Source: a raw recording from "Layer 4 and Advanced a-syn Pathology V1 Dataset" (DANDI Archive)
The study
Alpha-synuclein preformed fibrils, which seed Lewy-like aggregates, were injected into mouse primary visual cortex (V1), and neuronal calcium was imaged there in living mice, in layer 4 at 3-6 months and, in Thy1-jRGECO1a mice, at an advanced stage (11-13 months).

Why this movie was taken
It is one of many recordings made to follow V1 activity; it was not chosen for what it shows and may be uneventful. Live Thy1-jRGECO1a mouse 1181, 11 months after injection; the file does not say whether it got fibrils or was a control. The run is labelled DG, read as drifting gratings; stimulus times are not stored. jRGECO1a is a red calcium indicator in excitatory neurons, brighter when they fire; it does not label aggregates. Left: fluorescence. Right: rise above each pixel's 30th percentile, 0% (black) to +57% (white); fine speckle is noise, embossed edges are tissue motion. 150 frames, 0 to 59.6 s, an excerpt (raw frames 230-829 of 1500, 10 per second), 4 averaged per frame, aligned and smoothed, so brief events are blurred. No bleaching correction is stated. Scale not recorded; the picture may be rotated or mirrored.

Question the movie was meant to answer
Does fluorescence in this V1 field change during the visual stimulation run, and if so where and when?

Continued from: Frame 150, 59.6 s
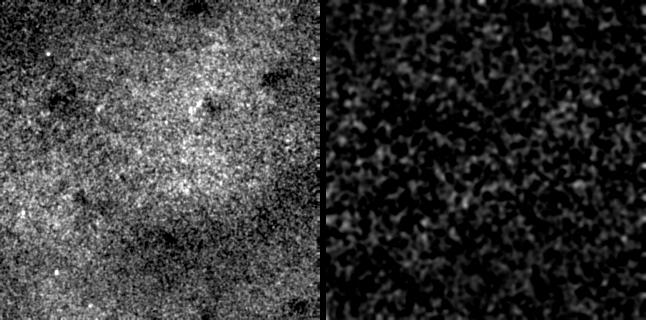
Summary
Excitatory neurons in V1 carry jRGECO1a, which brightens as firing admits calcium. Synaptic input shared by many cells should therefore light the neuropil, their mesh of dendrites and axons, with individual somata brightening as they fire. Here the neuropil dominated. A strong shared rise peaked at 18% at 3.6 s and did not return to baseline until about 6.8 s. Small swells of 3-5% crested at 10.4, 14.4, 18.0 and 22.4 s. A longer elevation from 25.2 to 29.2 s ended by 30.0 s and led into a trough 7% below baseline at 31.2 s. After a faint crest at 33.2 s, larger rises of 8-18% peaked at 38.0, 42.4, 46.0, 50.0, 54.4 and 58.0 s. The usual spacing was 4 s. The later peaks lost half their height within about 0.8 s, as withdrawn common input and calcium clearance would allow.

Small profiles brightened locally. The most convincing, on the flank, lit at 3.2-4.0 s and again at 37.6-38.4 s, during the two largest shared rises. A round profile in the central group brightened within about a second after several crests. Many other puncta were exchanged between neighbours while vessel-like patches changed outline, so small shifts in imaging depth probably contributed. No clearly outlined soma responded.

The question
Yes, fluorescence changes, mainly as field-wide neuropil rises on a 4 s rhythm. Dim and bright tissue gain about the same fraction; the dimmest tissue only looks weaker in the rise map because dim pixels are damped. The 37.6 s frame shows a rise clearly, against the quiet tissue at 0.0, 24.0 and 47.2 s; 29.2 to 30.0 s and 50.0 to 50.8 s show two ending.

Calcium is the best reading. The steadiest bright puncta do not brighten with the field, as changing laser power would make them, and vessel-like patches gain less than half as much as the tissue, which screen light leaking into the detector would not do. Residual lateral movement is half a display pixel or less and carries no clear 4 s rhythm.

Visual drive is likely but not proven. The same 4 s rhythm appears in two other grating runs of this mouse, at nearly the same phase of the run clock, and in one of two other mice's grating runs, but not in a spontaneous run from another animal. In other mice, V1 neuropil follows drifting gratings more reliably than neighbouring somata and varies together over at least 200 µm [PMC5519560]. Stimulus times are missing, so arousal or movement triggered by each trial could contribute. Orientation tuning and any effect of fibrils cannot be read from this movie.

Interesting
1. The rhythm is steady, but its size is not: crests range from about 2% to 18%. If each is a grating trial, orientation preference, adaptation or arousal could set the gain. I am confident of the period, less so of its cause. The stimulus log, with pupil and running records, would test it.

2. The flank profile is about twice as wide as the steady puncta and responds only with the two largest shared rises. It may be a small cell body or thick dendrite that needs strong common input. Two events are few. A depth stack and unaveraged frames would identify it, and would show whether other somata here are silent, weakly labelled, lost or out of plane.

3. Two isolated puncta stay bright from 0.0 to 59.6 s whatever the neuropil does. Accumulated jRGECO1a is a good candidate, since it forms bright, unresponsive puncta in lysosomes of V1 neurons [PMC4846379] and also in Thy1-jRGECO1a mice [PMC6181368]. Lipofuscin or processes along the optical axis are alternatives. Lysosomal staining, a second emission channel and a fine depth stack would distinguish them.

